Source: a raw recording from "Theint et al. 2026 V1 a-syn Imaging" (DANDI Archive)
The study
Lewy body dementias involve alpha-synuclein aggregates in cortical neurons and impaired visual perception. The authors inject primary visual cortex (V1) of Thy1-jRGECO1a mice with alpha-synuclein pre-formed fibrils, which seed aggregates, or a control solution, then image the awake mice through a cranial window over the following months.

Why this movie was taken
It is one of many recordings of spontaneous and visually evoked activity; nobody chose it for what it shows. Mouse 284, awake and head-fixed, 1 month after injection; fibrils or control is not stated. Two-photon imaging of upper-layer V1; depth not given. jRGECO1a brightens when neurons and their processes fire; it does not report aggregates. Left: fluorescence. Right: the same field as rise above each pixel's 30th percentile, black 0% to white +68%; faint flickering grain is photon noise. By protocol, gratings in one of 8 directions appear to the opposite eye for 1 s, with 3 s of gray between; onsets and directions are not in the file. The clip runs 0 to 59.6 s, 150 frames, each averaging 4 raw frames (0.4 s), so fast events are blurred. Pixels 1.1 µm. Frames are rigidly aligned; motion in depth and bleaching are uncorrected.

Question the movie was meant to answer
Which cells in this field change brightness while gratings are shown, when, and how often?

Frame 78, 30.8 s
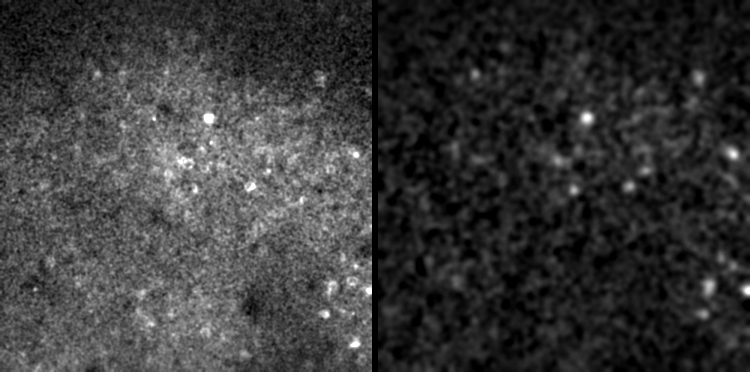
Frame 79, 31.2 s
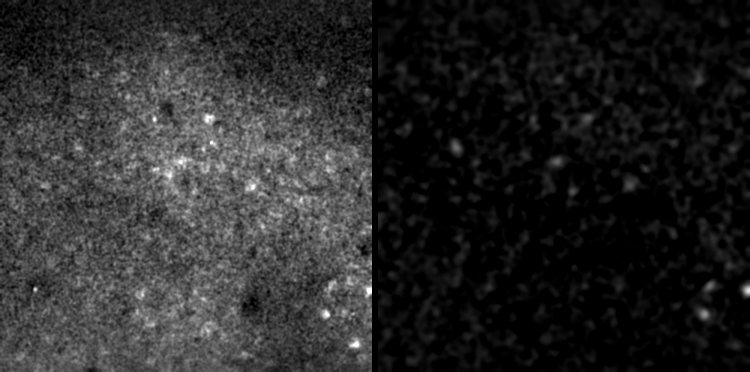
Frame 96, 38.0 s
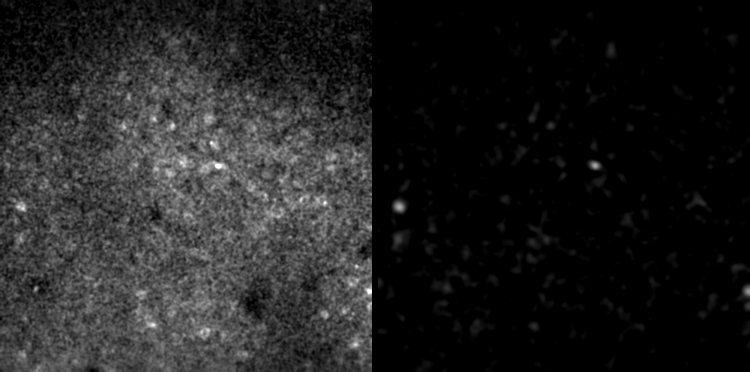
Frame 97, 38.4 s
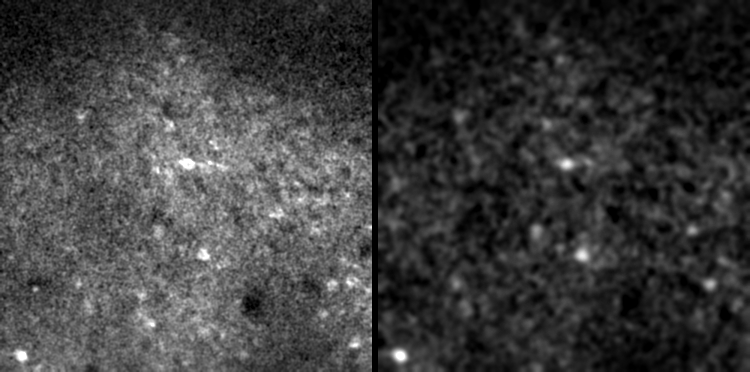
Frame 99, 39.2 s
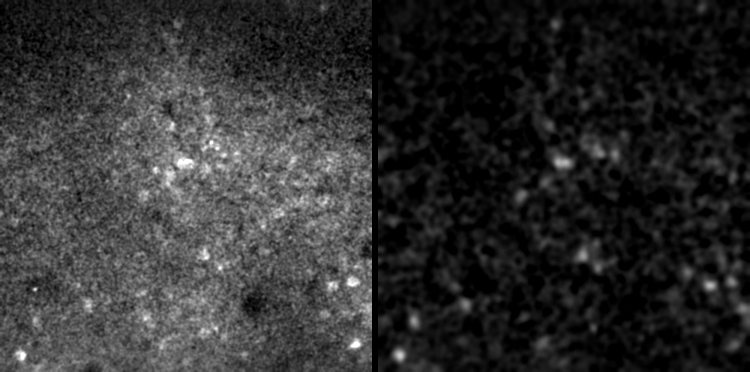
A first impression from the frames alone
A small set of separated neurons repeatedly fires together, often outside the shared response. Seen: the cell above centre is raised together with one or both neurons of a close pair right of centre around 24.8 to 25.2, 30.0 to 30.8, 34.0 and 57.2 to 58.0 s, usually over weak neuropil. Which member of the pair joins varies: the upper at 25.2 s, both at 30.4 s, the lower at 34.0 and 57.6 s. The association is loose, because the cell above centre fires without a strong partner at 19.6 s and the lower pair member fires without it at 52.4 s. Established: mouse V1 shows recurring co-active groups in spontaneous and evoked activity. Inference: these cells may share recurrent input or feature preference. The notes list the events separately and do not identify a recurring group.

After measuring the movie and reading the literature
Three neurons often brighten in the same cycles
In one minute of recording, one nerve cell in a mouse's visual cortex brightened together with one or both of two others in six episodes, mostly because they were active in the same 4-second stimulus cycles, and the grouping is no tighter than the best expected by chance among the roughly 100 active cells.

What cannot be tested comes first. The file has no grating onsets, directions or running record, and the same-mouse movies could not be registered. So why these cells act together, and whether they do so on other days, is untested.

The observation is partly right. One neuron above centre (A) was active together with one or both of a close pair (U above, L below) in 6 episodes, covering 15 of A's 21 active frames where chance gives about 6. A's and L's solo events at 19.6 and 52.4 s are also real. The cells are distinct somata; bleed-through and focus are unlikely causes.

Firing "outside the shared response" is not established. Half the cells, 54 of 108, follow a 4.0-s rhythm matching the protocol, and the median cell shows it in three other grating movies but neither black-screen movie. That this rhythm is the grating is inferred. A and L are individually locked to it (p=0.006 and 0.005); U is not shown to be (p=0.10). All six episodes lie 0.4-2.8 s into the cycle, but that window covers 7 of 10 bins, so it is weak evidence by itself.

What is shared is mostly the set of cycles in which the cells are active: cycle-mean correlations are 0.81 (A-U), 0.75 (A-L) and 0.49 (U-L), against 0.35, 0.12 and 0.05 within cycles. Some within-cycle agreement remains and goes against a purely cycle-level account: A-U (p=0.006), and A with L 0.4 s earlier (0.23, p=0.02). But A-U leans on two neighbouring cycles; without them its cycle-level correlation drops to 0.39, while A-L stays at 0.83.

The trio ranks high but was picked by eye. Just 1 non-neighbouring pair exceeds A-U and 21 of 202,778 triplets exceed the trio. Once selection is counted, A-U has p=0.22 and the trio falls below the median best triplet by chance. The field as a whole does hold excess correlation: 80 pairs above 0.35 where 16 are expected.

I therefore favour ordinary co-variation of grating-driven cells (about 65%), from shared tuning or shared state, over chance selection (20%) or a specific recurrent group (10%). Cycles strong in both A and L showed no common population pattern, so shared direction preference is not demonstrated. Averaging to 0.4 s hides fine timing but cannot create the link; the short excerpt lets two cycles weigh heavily.

Recurring co-active groups in awake mouse V1 are well described (PMC8376248; PMC11015011). The source paper could not be read, and this mouse's treatment is unknown, so nothing here bears on alpha-synuclein.

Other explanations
1. Chance grouping picked by eye from 108 active regions: about 20%. For: A-U p=0.22 and trio below the median chance best once selection is counted; A-U leans on two cycles. Against: single-pair p 0.0002 and 0.01; the field has 80 non-neighbouring pairs above 0.35 where 16 (95th percentile 22) are expected.
2. A specific recurrent group or private shared input beyond the grating response: about 10%. For: within-cycle A-U 0.35, p=0.006; lagged A-L 0.23, p=0.02. Against: U-L within-cycle 0.05, p=0.29; within-cycle A-U is 0.23 without cycles 7 and 8; 77 of 202,778 non-neighbouring triplets are tighter at cycle level.
3. Focus change or movement in depth: under 3%. Image match at the events is 0.61-0.64, ordinary for this clip (quartiles 0.620-0.639), and regression changes little. The index is indirect; depth motion itself was not measured.
4. Neuropil or bleed-through: under 3%. A is 69-87 µm away, all neuropil coefficients agree, and the closest pair correlates least.
Processing: averaging 4 raw frames (0.4 s) blurs timing, so 'together' means within 0.4 s and true lockstep cannot be tested; it cannot link cells tens of µm apart. The 1-px smoothing and rigid alignment cannot either. The excerpt is 60 s of about 150 s (15 cycles), so a few strong cycles can dominate r, as they do for A-U. A single focal plane was imaged.

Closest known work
PMC8376248 (opened), Long-term stability of cortical ensembles; the nearest. Same: awake mouse V1 L2/3, recurring co-active groups during gratings and without, tested against circular shifts. Differs: 50 repeats of one direction, several sessions over weeks, GCaMP.
PMC11015011 (opened), Stimulus encoding by specific inactivation of cortical neurons. Same: awake mouse V1, groups co-active on gratings. Differs: directions known, so orientation coding was shown; not possible here.
PMC8643497 (opened): alpha-synuclein fibrils in striatum raise pairwise correlations in somatosensory cortex during whisking, not at rest. Differs: area, delay and route; this mouse's treatment is unknown, so no link.
PMC13012721 (abstract only): noise correlations in V1 and higher visual areas, at population scale.
Left as new: nothing beyond one more example in one clip.

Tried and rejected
- My first draft said all three cells follow the 4-s rhythm. The single-cell test supports A and L only (2 of 3); withdrawn for U.
- Matching the field to the same mouse's two other movies, with flips and shifts: failed.
- Recovering direction from cycle-to-cycle population similarity or a fixed 8-trial order: lag-8 similarity 0.02.
- A wider group active in A-and-L cycles: none (p=0.19).
- Shift nulls for the best pair or triplet in a check let pairs share a shift, which leaks real correlations into the maximum; not relied on for this trio, replaced by cycle permutation. The same leak makes the other movies' best-triplet comparison descriptive only.
- The A-L shift p of 0.0 in a check is only 'none of the shifts exceeded it', on a trace with the middle cut out; not relied on.
- Not run: behaviour, direction labels, full 150-s session, raw frame rate (none available here).
- Duplicate frames: none.

